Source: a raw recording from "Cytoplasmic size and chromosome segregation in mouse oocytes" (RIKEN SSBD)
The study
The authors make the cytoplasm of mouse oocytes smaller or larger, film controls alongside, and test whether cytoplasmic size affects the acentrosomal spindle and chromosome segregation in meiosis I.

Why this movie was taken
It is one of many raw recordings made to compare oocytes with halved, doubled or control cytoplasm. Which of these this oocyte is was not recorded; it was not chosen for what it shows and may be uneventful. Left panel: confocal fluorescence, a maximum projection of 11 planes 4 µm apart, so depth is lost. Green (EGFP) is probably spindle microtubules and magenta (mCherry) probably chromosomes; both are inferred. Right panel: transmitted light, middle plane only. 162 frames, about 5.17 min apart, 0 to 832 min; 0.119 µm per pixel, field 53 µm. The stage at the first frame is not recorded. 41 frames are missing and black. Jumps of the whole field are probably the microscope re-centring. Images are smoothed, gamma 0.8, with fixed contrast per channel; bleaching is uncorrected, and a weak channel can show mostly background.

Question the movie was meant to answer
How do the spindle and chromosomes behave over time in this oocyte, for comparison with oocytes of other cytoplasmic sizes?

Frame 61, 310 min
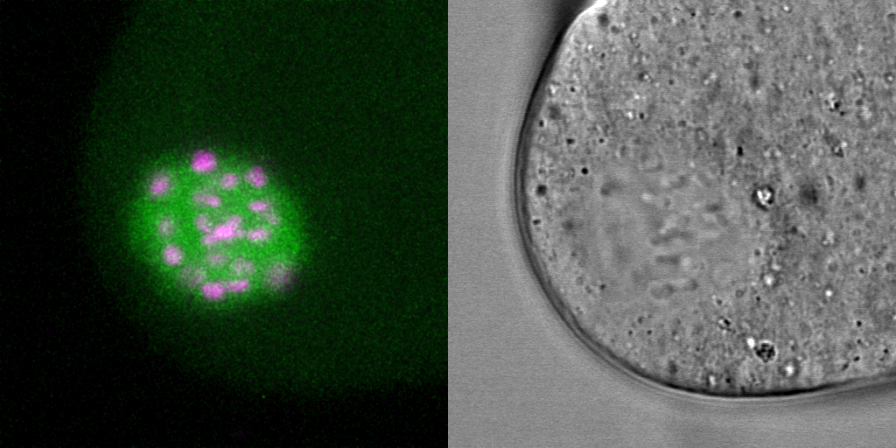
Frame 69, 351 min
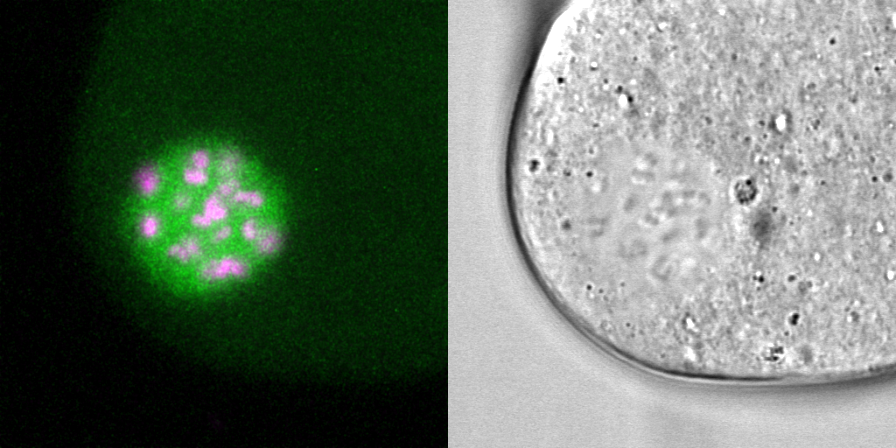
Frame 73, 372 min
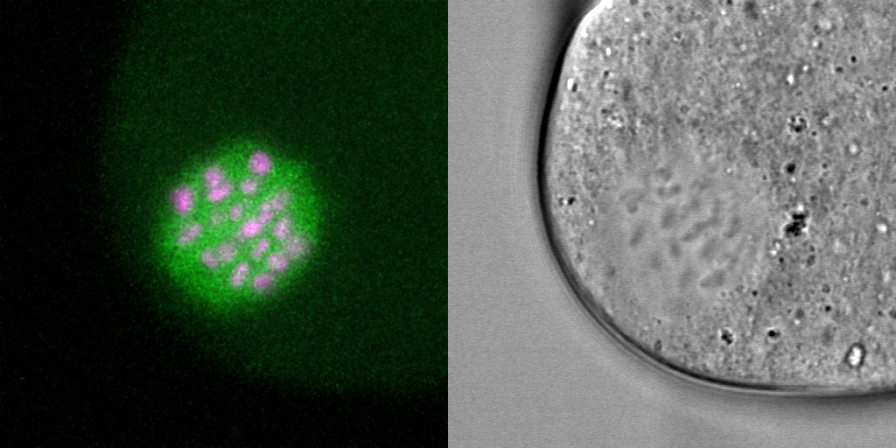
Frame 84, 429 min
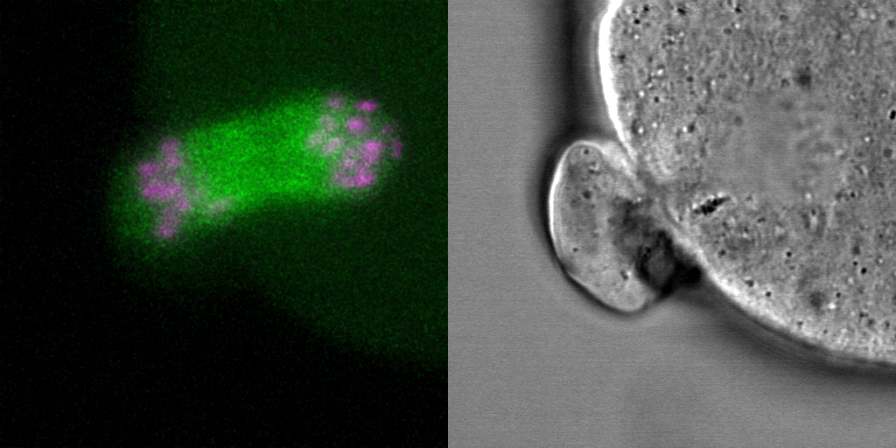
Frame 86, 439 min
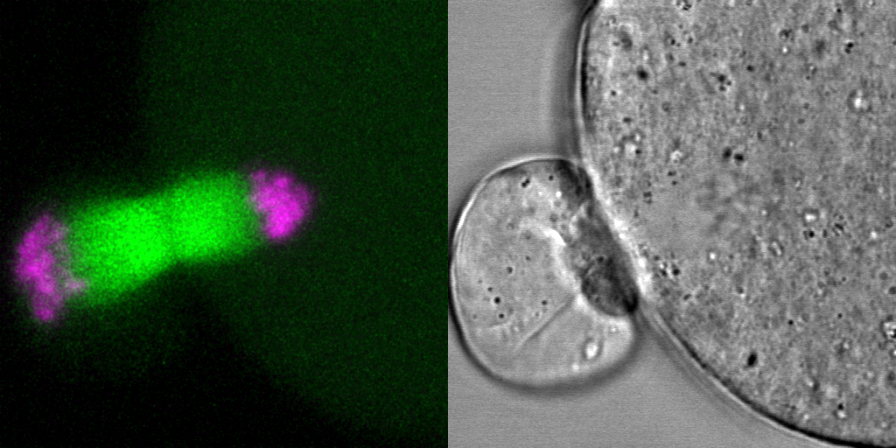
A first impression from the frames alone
The meiosis I spindle elongates early, then rounds up while its bivalents share an axis. Frames: the microtubule mass is 24–26 µm long and narrow at 93 min (aspect about 1.8), broadens to about 24 by 20 µm at 202 min, and is nearly circular (19–20 µm) at 310–377 min. Established: mouse meiosis I spindles usually go from a ball to a stable barrel, so shape normally changes the other way. Tilt alone could make a barrel look round. However, at 372–377 min most elongated bivalents lie parallel in the projection, and many are sharp together in the single transmitted plane, so their pulling axis lies largely in the image plane. Inference: the spindle may really be short and nearly apolar, with bivalents stretched by local antiparallel bundles rather than by two focused poles. Early elongation that is then lost could be failed pole maintenance, possibly related to cytoplasmic size or to dispersed organising centres.

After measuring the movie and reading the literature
Round-looking egg spindle still has two ends
In one mouse egg the chromosome-separating spindle is long early and looks round before division, but its chromosomes form a loose band with clear zones on both sides, so it has two ends rather than none; whether it really shortened or is partly seen at a slant cannot be settled from this flattened recording.

A mouse oocyte builds its first meiotic spindle without centrosomes. Normally a ball of microtubules lengthens into a barrel and stretches the bivalents along it (PMC12457643). In this one oocyte the outline runs the other way. It is 25.5x13.2 µm at 93 min, 23x18 at 202 min and about 18.5-20 by 17-18 µm at 320-398 min. The change is gradual and not a saturation effect. The bivalents share an axis firmly at 372-398 min (6 of 6 frames) but less surely at 310-367 min (4 of 9).

Three tests that the proposed mechanism needs could not be run: a 3D length, a pole marker, and a comparison by cytoplasm size, since the class is unrecorded. What can be tested goes against an apolar spindle. In 15 of 15 late frames the chromosome cloud is narrower along the bivalent axis, and microtubule caps free of chromosomes are larger along it than across it. L4's round early spindle shows this in only 8 of 16 frames and has no caps; barrels lying mostly in plane show larger caps along the axis in 72 of 72. A two-way anaphase is seen 26-31 min later, after four missing frames. I infer two sides; pole focus is untested.

Why the outline is round is open. The maximum projection could produce it: a 24-27 µm barrel tilted 52-73° would fit the outline. This oocyte's MII spindle and late L32 do seem to turn end-on. But in those turning spindles the chromosome cloud stops being narrower along the axis (3 of 9 and 2 of 11 frames), unlike 15 of 15 here. If the plate is circular, even a very thin one implies a true length near 21-22 µm, with 1 of 15 frames reaching 24 µm, so some real shortening from about 25 µm is favoured (55%). If the plate is only 0.8 as deep as wide, a tilted unchanged barrel remains possible (35%), and the model behaved poorly on controls. Transmitted-light cues and bivalent length did not decide.

No other movie repeats the whole sequence (0 of 3); L21 shortens from 38 to about 30 µm but stays a barrel. The nearest opened paper, PMC5797964, already describes early elongation with scattered chromosomes and later shortening after HSET overexpression. What may be new is a single oocyte, without a recorded motor change, reaching a nearly round outline. The source paper's text and figures could not be opened; its abstract covers only the general topic. The shape change is confirmed; the apolar mechanism is not supported; failed pole maintenance is untested.

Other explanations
1) Unchanged 24-27 µm barrel tilted 52-73° out of plane (outline arithmetic): about 35%. For: outline width stays 17-18 µm; the axis turns by tens of degrees in 310-398 min; this oocyte's MII spindle later goes from 21.6x12.7 to 15.9x12.8 µm as its chromosomes become a filled disc and caps vanish, and L32 does likewise. Against: in those turning spindles the chromosome cloud is narrower along the axis in only 3 of 9 (MII) and 2 of 11 (L32) frames, and 0 of 14 once round, against 15 of 15 here; bivalent blobs are not shorter than in other movies (2.4 against 2.4-2.6 µm, a check, a weak measure because bivalents merge).
2) Apolar spindle with bivalents stretched only by local antiparallel bundles (first reader): about 7%. Against: caps and band in 15 of 15 frames, bipolar anaphase.
3) Segmentation, exposure or bleaching artefact: about 3%. Mean green in the mask is steady through the main decline and the same code gives clear barrels elsewhere.
4) Failed pole maintenance, dispersed organising centres or cytoplasm size as the cause: untested; a cause that could sit under real shortening.

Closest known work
PMC5797964 (opened, passages), nearest: HSET overexpression makes mouse meiosis I spindles elongate early (mean 36 µm), skip the ball stage and scatter chromosomes from pole to pole; spindles then progressively shorten to control size by NEBD+7h. Same: early elongation, chromosomes spread along the spindle, later shortening. Different: overexpression, 3D lengths, and the spindle stays elongated with thin, pointed poles. Left as new here: at most one oocyte with no recorded motor change whose outline becomes nearly round while two-sided.
PMC12457643 (opened, passages): controls go from apolar sphere to elongated spindle by 3D ellipsoid fit, elongation stretching bivalents; the opposite shape course.
PMC7253481 (opened, passages): calls MI spindles bipolar above 3D aspect ratio 1.2 and requires 1 h without collapse, so loss of bipolar shape before anaphase is a recognised category.
Found by search only, not opened: PMC4501430, PMC12214816.

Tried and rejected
Could projection have made it? Yes: the maximum projection of 11 planes removes depth, so a tilted barrel can look round, and two round-looking spindles here (MII of this oocyte, late L32) are best read that way. Averaging is not involved; four missing frames hide anaphase onset.
Transmitted-light contrast gradient as a depth cue: along the bivalent axis r 0.47±0.15 against -0.04±0.12 across at 372-398 min, but L21's in-plane barrel gave 0.35±0.12, so not specific; dropped. Blob length as a tilt gauge: weak because bivalents merge. Transmitted-light texture anisotropy: 1.37 here at 372-398 min, but only 1.20 at 310-367; L21 1.34, L4 1.74, L32 2.13, so it does not separate tilt from rounding. Structure-tensor axis failed in tight plates of other movies, so the green long axis was used there. Volume conservation: third axis unknown. My first preference for tilt as the main cause was lowered after the band test.

